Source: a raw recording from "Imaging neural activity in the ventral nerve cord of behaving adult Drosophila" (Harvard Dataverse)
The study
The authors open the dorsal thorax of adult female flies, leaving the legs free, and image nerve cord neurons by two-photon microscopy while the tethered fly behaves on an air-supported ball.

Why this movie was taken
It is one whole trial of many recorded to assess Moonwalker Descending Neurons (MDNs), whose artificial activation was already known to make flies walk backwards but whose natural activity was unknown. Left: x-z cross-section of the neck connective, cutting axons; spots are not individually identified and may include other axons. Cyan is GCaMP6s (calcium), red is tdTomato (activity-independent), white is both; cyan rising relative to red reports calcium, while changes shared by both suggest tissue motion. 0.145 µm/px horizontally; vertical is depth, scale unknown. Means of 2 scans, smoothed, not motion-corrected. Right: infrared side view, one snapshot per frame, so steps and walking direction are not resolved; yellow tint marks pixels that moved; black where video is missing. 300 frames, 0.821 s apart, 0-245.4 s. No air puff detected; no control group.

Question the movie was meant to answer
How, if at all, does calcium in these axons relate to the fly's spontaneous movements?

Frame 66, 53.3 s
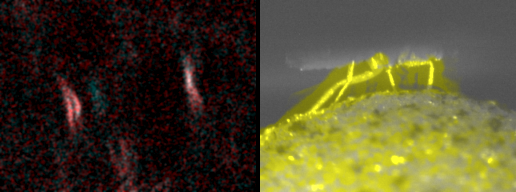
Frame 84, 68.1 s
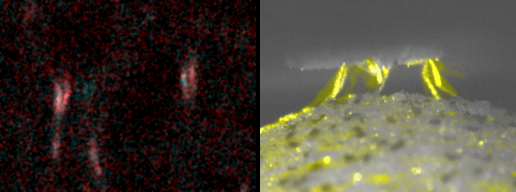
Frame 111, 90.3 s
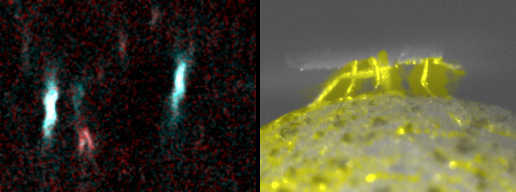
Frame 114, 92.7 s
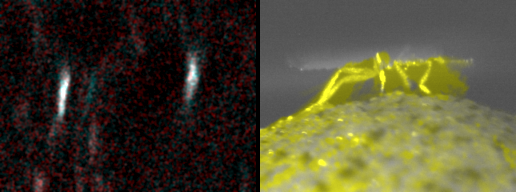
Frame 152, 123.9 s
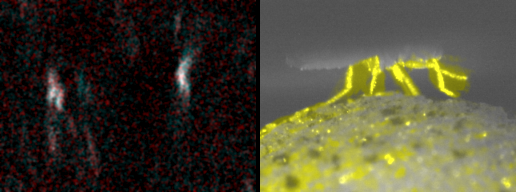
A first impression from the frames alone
Shared calcium rise begins during a standstill, before the fly visibly moves off. Seen (notes): legs and ball are nearly motionless at 87.0-88.6 s, yet GCaMP6s relative to tdTomato climbs on both sides from tdTomato-weighted at 85.4 s to GCaMP-weighted at 87.8-88.6 s. Movement returns only at 89.5 s. The axons stay single and in place in the pause, which argues against tissue motion. Known: driving MDNs makes flies walk backward. Inference: the axons may carry a preparatory or initiating command that builds before the next action, so they would not merely report stepping. It is one clear event in this trial, with a weaker parallel near 138.7 s. Pauses at 11-13, 131 and 151 s had no such rise.

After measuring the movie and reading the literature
Backward-walking neurons light up when flies stop
Calcium in a fly's putative backward-walking command axons climbed on both sides while the fly stood still, and in six clean stops from two flies the rise came with stopping, though most rises in these trials still happen while the fly is moving.

Moonwalker Descending Neurons make flies walk backward when driven. The first reader saw their putative axons brighten while the fly stood still, and suggested a preparatory signal for the next action.

The observation holds. At 87.0-88.6 s 0.1-0.8% of side-view pixels move, against 50-55% in walking, while the calcium ratio climbs from about 0.5 before the stop to 1.20 on the left and 1.55 on the right. The reference dye is flat on one side, gains a quarter on the other, and the axons stay in place.

What it means is less settled. Ball direction could not be recovered, so small backward steps at the stop, the context the paper reports, remain possible. A three-frame pause cannot tell stopping from starting, and in this fly calcium climbs further across both clean restarts.

The other movies favour stopping. In a second fly that stands for 7-31 s, calcium rises at 4 of 4 stops and does not rise at restarts; three restarts were unprompted and one followed an air puff. A second trial of the first fly gives a near copy. Altogether 6 of 6 clean stops in two flies rise, on average +0.76 log units against a shifted-control spread of 0.14, and all survive a one-frame sync error. The reference dye also rises, by +0.18, so part is optical; GCaMP rises +0.94 and a midline axon stays flat.

Against this reading: four of the six events come from one fly and were chosen after seeing the traces; looser rules give 6 of 8 or 10 of 17. Most big rises happen while the ball moves. At stops that turn into front-leg grooming calcium falls, 12 of 12, though it is high beforehand. The third fly offers no clean stand.

Averaging two scans per frame and the fixed contrast cannot create a two-sided rise, but they blur timing to about a second, and saturation understates the peak. Picking still frames from a tint based on legs and ball could miss head or abdomen movement.

Seen: calcium rises around clean stops. Untested: cause, spike timing, any braking role. The nearest paper opened is the source, PMC6197219, which reports MDN activity before backward walking; stop alignment is what is left as new. PMC8298091, where MDN contacts a neuron whose activation makes adults pause, makes a braking role plausible only. Seven searches found no natural MDN recording aligned to stopping.

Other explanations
1. Preparatory or initiating command (first reader), about 17%. For: calcium is high and still climbing at both fly2 restarts. Against: pooled restart changes are -0.002 (p=0.98, n=9) standing and -0.024 (p=0.84, n=12) grooming; three unprompted fly1 restarts do not rise; frame 17 restarts at low calcium, with a small rise afterwards (0.80 to 1.05). Three-frame pauses cannot separate stop from start, so it stays open for this event.

2. Backward steps at the stop or a backward restart, about 20%. For: the paper links MDN events to brief backward walking. Direction could not be recovered. Against: the rise continues for several motionless frames and stays high for many seconds in fly1, longer than the ~1 s half-decay the paper gives.

3. Motion, focus or crosstalk, about 4% for the whole effect. For: the tdTomato rise of +0.18 at stops. Against: GCaMP +0.94, a flat midline axon, axons in place.

4. Chance in an often-active pair, with events chosen afterwards, about 10% (16 large rises in 245 s in the main trial).

5. Unseen proboscis, head or abdomen movement: possible, not testable; folded into the remainder.

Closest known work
Nearest: PMC6197219 (opened, passages): the same data; MDN calcium before backward walking, left-right correlation. Left as new: alignment to full stops, the held level in standing, the fall in grooming.

PMC8298091 (opened, passages): MDN and Pair1 are synaptic partners in larva and adult, and Pair1 activation makes adults pause. Same: a route from MDN to stopping. Differs: activation, not natural MDN activity.

PMC13001486 (preprint, one passage): MDN activation in Inx8-knockdown flies gave pausing. Differs: artificial activation.

PMC6097840 (abstract only): larval MDNs activate backward and inhibit forward locomotion.

PMC11446846 (opened, passages): halting neurons FG, BB, BRK; MDN used as a backward-walking driver.

PMC9605690 (opened, passages): descending-axon population imaging; a very small fraction encode resting; no backward-walking analysis and no MDN identification in what I read.

PMC7710706 (opened, passages): MDN targets; cites sustained MDN calcium in backward walking.

PMC7821901 (abstract only): mouse V2a neurons excited at locomotor arrest; analogous.

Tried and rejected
- Restart alignment: no pooled effect; the same measure finds the stop effect (+0.515, n=8, of which one is negative, the grooming-then-stand pause at frame 13).
- Ball direction from snapshots: works for still pairs (1 px, correlation 0.96 or better), fails when moving.
- Frame-by-frame correlation of ratio change with ball slowing: 0.17 or less in size, so no graded link with speed.
- Lower red axon and mid cyan spot of the main movie as controls: too dim and noisy; a midline axon of 170502 was used.
- Whole-trial ratio against movement: weakly negative in all four movies (rho -0.20 to -0.48). Median log ratio in standing against walking: 0.17/-0.05, 0.16/-0.03, 0.19/-0.03 and 0.54/-0.32, but the first three rest on 7, 4 and 2 still frames. Ball-still frames with leg movement are also high in three movies (0.29, 0.28, 0.95), so the level is not specific to motionless legs.

